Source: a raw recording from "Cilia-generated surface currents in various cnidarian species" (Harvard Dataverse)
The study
The authors filmed live cnidarians from many groups (including corals, anemones, zoanthids, octocorals, hydrozoans and jellyfish) after applying a concentrated suspension of fluorescent beads, to trace any water movement along the body surface. There are usually three specimens or colonies per species; no treatments or controls are recorded.

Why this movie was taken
It is specimen #2 of Zoanthus sociatus, a zoanthid whose colonial polyps each have an oral disc fringed by tentacles. It is a single-panel, magnified colour video under red fluorescence lighting. The 63-75 µm beads are bright dots or clumps, or discs when out of focus; glow makes them look larger. Tissue tint depends on the lighting; no tissue stain is recorded and cilia are not labelled. When the beads were applied is not recorded. The 300 frames, 0.1668 s apart, cover 24.0 to 73.9 s of a 158 s video (one frame in five kept, dark margins cropped, excerpt chosen for a steady view). Pixel size and orientation are unknown. Beads can also move by sinking, leftover flow or the animal's own movements, and can stick in mucus; whole-view shifts or focus changes may come from the camera.

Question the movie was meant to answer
Do beads move relative to the polyp's surface, and if so where, in what direction and how fast; and does the animal itself move?

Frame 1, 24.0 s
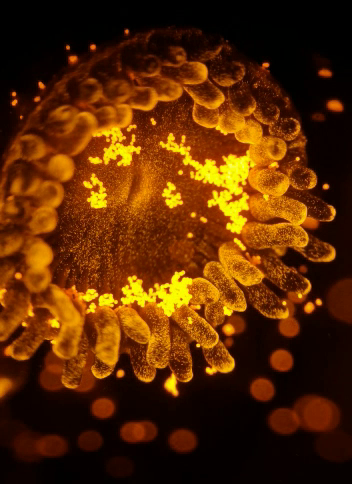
This is a single Zoanthus polyp, open and viewed onto its oral disc. The disc is ringed by two crowded cycles of short, blunt tentacles, and the slit at its centre is probably the closed mouth. Faint radial lines toward the margin likely mark where the internal mesenteries attach. The fine speckling in disc and tentacles is probably autofluorescence from the tissue or its symbiotic algae, and is much too small to be the beads.

In other anthozoans, ciliated epidermal cells beat beneath or within a mucus film and carry particles across the disc, outward to clean it or toward the mouth to feed, while muscles bend the tentacles and close the disc. The beads test whether this polyp drives such transport, though cilia themselves cannot be seen.

The polyp is now expanded, with no sign of the whole-disc closure that a strong disturbance can trigger. Most beads sit in clumps against the inner tentacle bases along two stretches of the margin, with smaller groups and single beads nearer the mouth. Their chained, cohesive arrangement suggests mucus binding or bead-to-bead sticking. Marginal build-up would fit outward ciliary transport, but sinking down a tilted disc or uneven application could produce it too; one frame cannot show movement.

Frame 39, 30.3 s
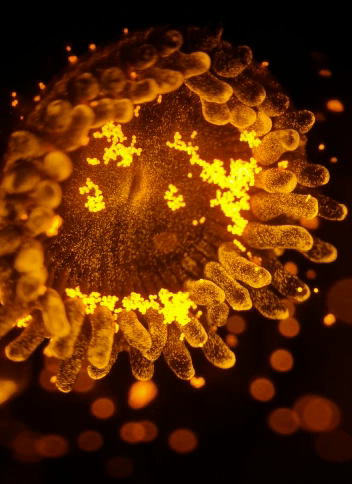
The polyp is unfolding its tentacle crown while it carries some beads outward across its disc. Round much of the margin the tentacles swing outward within 6 s, by up to about three apparent bead widths, probably by muscle relaxation and hydrostatic filling. The mouth, the disc around it and the background beads stay put, so this is the polyp moving, not the camera. Along one margin, tentacle bases move outward while some tips draw in, and the clumps there pull in their projections and pack against the bases.

A single bead between mouth and margin crosses disc that is not visibly deforming at nearly two bead widths per second, roughly 0.1 mm/s if apparent width is near true size, then slows at an inner tentacle base. A small group on another side of the mouth moves outward by over four widths, and one bead runs about eight widths from an inner tentacle's base toward its tip. The clumps near the mouth creep by less than one width, probably held by mucus or their own bulk. Outward travel in several directions favours ciliary cleaning over simple sinking. However, a loose bead goes the other way, about nine widths from an outer tentacle inward over an inner one, so water above the tentacles moves differently, through return flow or leftover current. A lump beyond the tentacles drifts away and out of focus.

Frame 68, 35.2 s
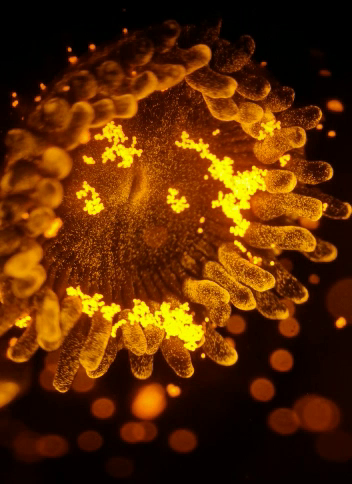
The polyp keeps moving surface beads outward and its crown keeps opening, while loose beads above the tentacles are carried inward. A single bead beside the sheet's inner chain travels just over three apparent bead widths outward in 5 s, roughly 45 µm/s if apparent width is near true size. The mouth stays in place while smaller clumps on both sides creep outward by less than one width; their bulk or mucus probably adds drag. Along the margin where clumps were packing, the bead sheet parts into two, a chain trails into the gap between tentacles, and the largest mass slides over a tentacle base. Here inner tentacles bend or shorten, so muscle may be helping the shedding. In another sector the tentacles lean outward, carrying a clump with them.

Two loose beads cross inward from the outer tentacles, over tentacles that hardly move; the faster covers about 13 widths in 5 s. An out-of-focus spot over the disc, probably a suspended bead, also drifts toward the mouth. One bulk current is therefore a poor explanation. Surface ciliary transport outward with return flow above it fits better, and cilia do drive vortices over coral tissue (PMC7200650), but leftover flow could also carry the loose beads, cilia remain unseen, and sinking may contribute at the margin.

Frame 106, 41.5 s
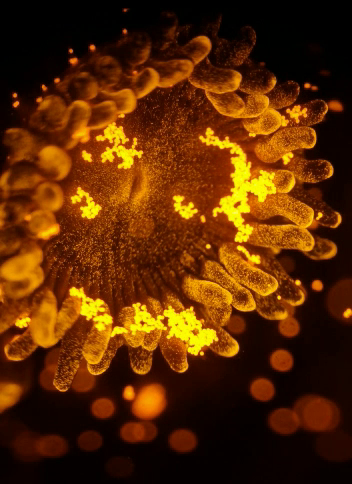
The polyp's outward transport continues over disc and tentacles, while loose beads that had drifted in above the tentacles mostly turn back. The mouth stays put while a bead pair on the loaded side crosses about seven apparent bead widths in 6 s and reaches a tentacle base. The clump nearer the mouth covers roughly two, so transport speed varies with load and place. A neighbouring bead pair hardly shifts, and the big clump on the mouth's other side is almost stationary, probably held by mucus; a smaller one beside it still creeps the opposite way, outward.

On the loaded margin, the sheet's inner chain swings outward while its leading edge climbs a tentacle. A nearby clump passes from the tentacle bases onto an outer tentacle. Of three loose beads that had come inward, one runs on to the edge of the sheet, while two turn round near an inner tentacle base and travel back out along an outer tentacle. That reversal fits beads dropping from an inward flow into outward surface transport, though changing water movement could do the same. Some tentacles bend or extend, so muscle and hydrostatic pressure probably assist, but the lone pair crosses disc that is not visibly deforming. This favours ciliary cleaning, while the suspended spot still drifts toward the mouth.

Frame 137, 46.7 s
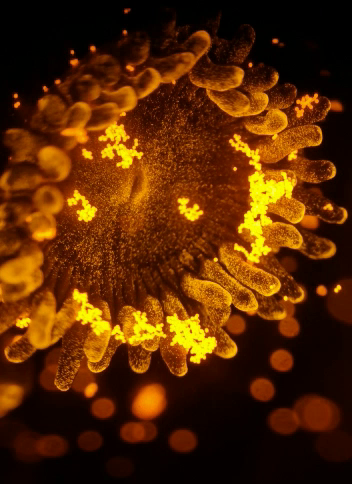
The polyp is now clearing its most heavily loaded margin quickly. Over 5 s the bead sheet there moves outward as a nearly cohesive body, and its inner chain advances about six apparent bead widths while the mouth stays put. The nearest tentacle bases move far less, so this is mostly transport over the surface. Two inner tentacles under the sheet shorten or bend, their visible tips drawing in by about two widths, while neighbours lean outward, so muscle probably helps the load climb over them.

A bead or pair beside the near-mouth clump, perhaps the one that barely shifted before, travels outward and joins the sheet within about 3 s. The clump itself advances only about one bead width, again suggesting mucus or drag. Across the mouth, the smaller clump creeps outward. The larger, which had been edging very slightly toward the mouth, begins at about 44 s to edge outward instead, perhaps because a mucus attachment gave way or cilia beneath it began to win.

Clumps on outer tentacles also advance toward the tips. One bead behind the sheet instead moves along the margin, perhaps riding in water above the epithelium, so flow is not purely radial. Ciliary cleaning remains the best explanation, though unproven.

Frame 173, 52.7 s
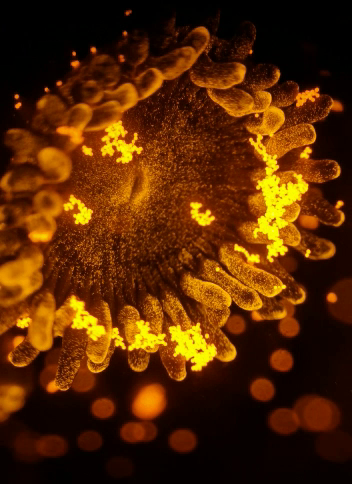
The polyp keeps sweeping its loaded margin clear, with the bead sheet now riding along the tentacles. The mouth stays fixed while the sheet advances about three bead widths and uncovers the bases of two inner tentacles whose tips barely move. It is therefore sliding over tentacle surface. A short chain separates from its trailing end, probably where cohesion gave way between tentacles. The adjacent tentacles bend or shorten, so muscle may still contribute.

The near-mouth clump covers two to three bead widths in 6 s, faster than before. Across the mouth both clumps now creep the opposite way, outward, by about one width each, so the large one is being cleared too, only slowly. One small clump reaches an outer tentacle's tip.

A suspended pair drifts in from outside to an outer tentacle, while the bead behind the sheet probably continues along the margin. Water near the tentacles thus seems to move differently from surface-bound cargo, through recirculation or leftover flow.

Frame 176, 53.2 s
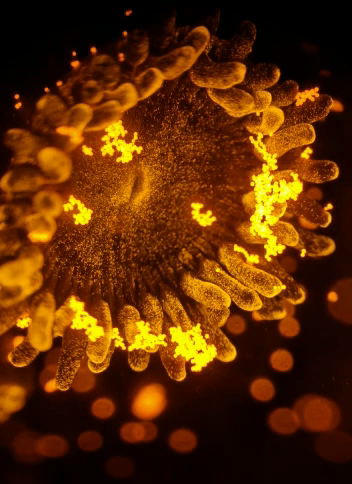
The polyp briefly interrupts its outward clearing with a local muscle twitch in the most heavily loaded sector. An inner tentacle under the bead sheet and an outer one behind it pull in by about three apparent bead widths within half a second, mostly in the first 0.3 s. Neighbouring tentacles shift much less, while the mouth and the out-of-focus beads beyond stay put, so neither the camera nor a whole-disc closure explains it.

The sheet is carried back toward the mouth by about one to one and a half bead widths, several times faster than its recent outward progress. Riding on contracting tissue explains this better than reversed cilia, especially as the near-mouth clump still edges slightly outward. Longitudinal tentacle muscle is the likely driver. Bead contact may have triggered it, but a spontaneous twitch is equally possible. Muscle activity here can therefore set the load back as well as help shed it, as I suggested earlier.

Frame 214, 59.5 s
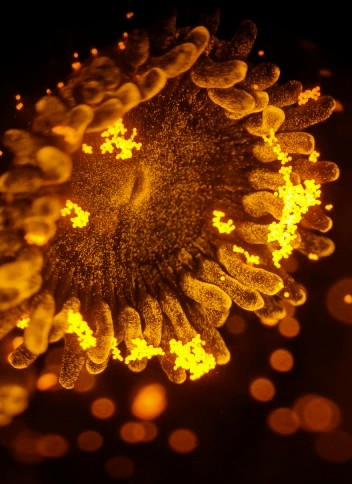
The polyp has resumed steady outward clearing after the contraction. The bead sheet makes up the lost ground and more, gaining about four apparent bead widths in 6 s at a nearly even pace. It uncovers more of three inner tentacles while neighbouring tentacle tips hardly move. The outer tentacle that pulled in has not re-extended appreciably, so the sheet is not simply being carried back by relaxing tissue; it slides over the epithelium. The near-mouth clump keeps similar time over disc that is not visibly deforming. Its faster progress suggests that mucus tethering has eased or that it has reached stronger ciliary beating.

Clumps in the other loaded sector also climb their tentacles by roughly two bead widths with little tip movement. One bead even passes from an inner tentacle's tip onto an outer tentacle, so the two cycles can relay cargo outward. In contrast, the detached chain stays wedged between tentacles and the larger clump across the mouth gains only about half a width, so local adhesion or geometry still limits clearing. Ciliary cleaning remains the best explanation, though sinking may assist on the outer tentacles.

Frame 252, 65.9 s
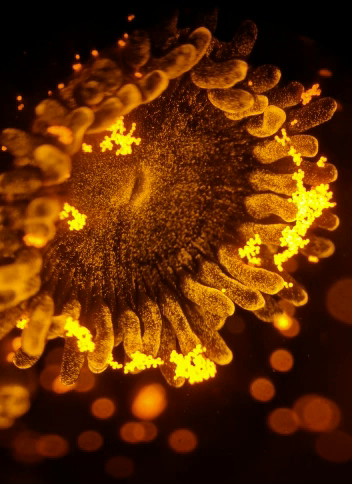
The polyp keeps clearing its most heavily loaded margin, and the near-mouth clump has now left the open disc. It covers about seven apparent bead widths in 6 s, moving faster in the second half. It veers into the gap between two inner tentacles and joins the chain wedged there, which hardly moves until contact. The tentacle bases and mouth stay nearly put, so surface transport remains the best explanation. The gap probably funnels and snags cargo, while mucus or bead stickiness binds the aggregates.

The sheet slides outward another three bead widths, exposing more inner tentacle surface without a repeat of the twitch. It also overtakes a nearly stationary cluster of two or three beads beside an outer tentacle's tip and carries it along, so beads only a short distance apart can feel different flow or adhesion. Clumps in the other loaded sector gain about one to three widths.

Between these sectors, two single beads move sideways across tentacles in roughly opposite senses, so local transport is not strictly base-to-tip. Across the mouth, both clumps creep only slightly outward.

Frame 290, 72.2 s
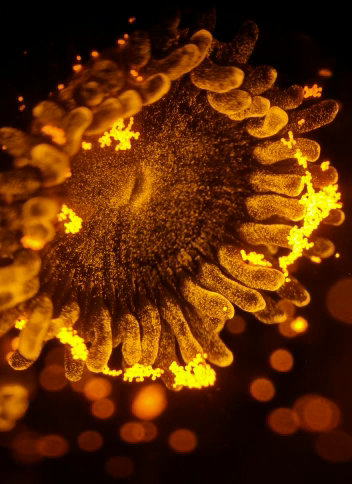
The polyp is still moving cargo outward, but progress has slowed now that most of the load sits in gaps and near tentacle tips. The aggregate from near the mouth collapses within about 2 s from an open cluster into a narrow strand alongside an inner tentacle, then advances only slightly. This supports the gap funnelling and snagging cargo, with mucus or bead stickiness probably holding it together.

The main sheet gains roughly one and a half bead widths in 6 s and uncovers more of several inner tentacle ends, whose tips shift much less. In the other loaded sector, clumps gain a similar distance, but the tentacles beneath them extend or lean outward by a good third of that, so part of the gain is posture rather than surface transport. The clumps now overhang inner tentacle tips without visibly letting go, so reaching a tip does not ensure release. Across the mouth, the large clump gains about one width, no slower than earlier. A lone bead crosses a tentacle obliquely by about four widths, suggesting that light cargo meets less drag.

A free bead drifts in from outside toward the tentacles, opposite to the surface load. This again favours local ciliary transport over one bulk outflow, without proving it.

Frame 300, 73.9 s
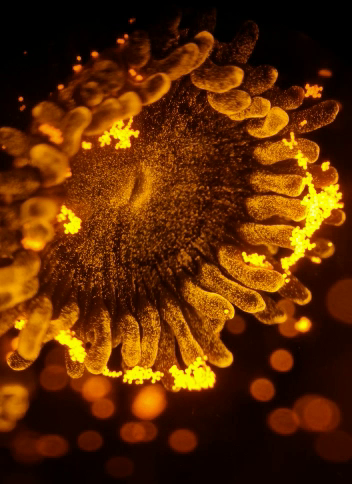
The polyp keeps its marginal cargo creeping outward at about the same rate as before, without another muscle twitch. The main sheet and the clumps at the tips of the other loaded sector each gain roughly half an apparent bead width or slightly less in under 2 s, while the mouth and most inner tentacle tips hardly move. That is around 15–20 µm/s if apparent width is close to true bead size. The strand in the gap and the lone bead beyond it also slide slightly outward, so neither is fully stuck. Across the mouth, the large clump edges outward nearly as fast as the main sheet, so clearing now proceeds slowly on both sides.

The free bead from outside travels over two widths inward until it overlies an outer tentacle, though contact is uncertain, while an out-of-focus spot nearby drifts away. Surrounding water therefore moves differently from surface cargo. The disc sector facing the main sheet is now clear, with most of its load on the tentacles. Outward ciliary cleaning still fits best, but sinking may help at the margin.

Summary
The polyp moves beads from its oral disc onto its tentacles, most likely by ciliary beating beneath or within mucus, while muscle and hydrostatic pressure set tentacle posture. At 24.0 s, beads lie mainly against the inner tentacle bases, with smaller groups nearer the mouth. By 41.5 s the tentacle crown has opened outward and marginal clumps are climbing it, while the mouth stays put. In the same period a few loose beads drift inward above one group of tentacles, and two of them turn back outward. From about 42 to 52.7 s the largest bead sheet leaves the disc as a cohesive body. At 53.2 s a fast local tentacle contraction pulls it back slightly, but outward movement more than recovers the loss by 59.5 s, although the outer tentacle has not re-extended. The near-mouth clump speeds up, enters a gap between tentacles by 65.9 s and collapses into a strand by 72.2 s. Across the mouth, the large clump edges slightly inward until about 44 s, then creeps outward by three to four bead widths. At 73.9 s the disc facing the main sheet is clear, but most of that cargo remains on the tentacles.

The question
The movie largely answers this. Beads clearly move relative to the polyp: outward over the disc, then mostly base-to-tip along tentacles. Clumps creep at about 0.1 apparent bead widths per second up to about 1, and the fastest lone beads on the surface reach about two, or roughly 5 to over 100 µm/s if apparent width is near true size. The frames from 41.5 to 65.9 s show this best, because the mouth and disc stay fixed and most tentacle tips move little. Loose beads above the outer tentacles move differently, some inward at two to three widths per second. The animal also moves: its crown opens, mostly between 24.0 and 41.5 s, and tentacles contract at 53.2 s. Outward travel on different sides of the mouth argues against a single bulk current, and in another take of this specimen and in specimen 3 scattered beads likewise gather at the disc rim on several sides. Cilia remain unseen, there is no control, and sinking may contribute at the margin.

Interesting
First, transport is uneven in place and time. The near-mouth clump accelerates toward the margin, while the large clump across the mouth starts outward only after about 44 s and stays slow. Cilia may beat harder or mucus may differ by region, but load and tilt could also matter. I am confident of the pattern and unsure of the cause. Single, well-spaced beads on a levelled and then rotated polyp, with high-speed imaging of cilia, would separate these.

Second, the 53.2 s contraction involves only a few tentacles beneath the load, never spreads to whole-disc closure, and relaxes slowly. It could be a local response to contact or spontaneous activity. The contraction is clear, but its trigger is unknown. Contraction rates with and without placed beads, and with a muscle relaxant, would test this.

Third, surface cargo goes out while some loose beads come in above the tentacles. In black corals, ciliary flow forms vortices that move toward the mouth and then out toward the tentacles (PMC13319206), so recirculation is plausible here, but leftover flow is not excluded. Neutrally buoyant tracers filmed from the side, long after bead application, would tell.

Fourth, cargo accumulates near tentacle tips without visibly leaving, although one bead passes from inner to outer tentacle. Mucus may hold waste until bulk flow removes it; I am moderately unsure, since beads may simply stick together. Longer filming with mucus staining, with and without gentle flow, would tell.

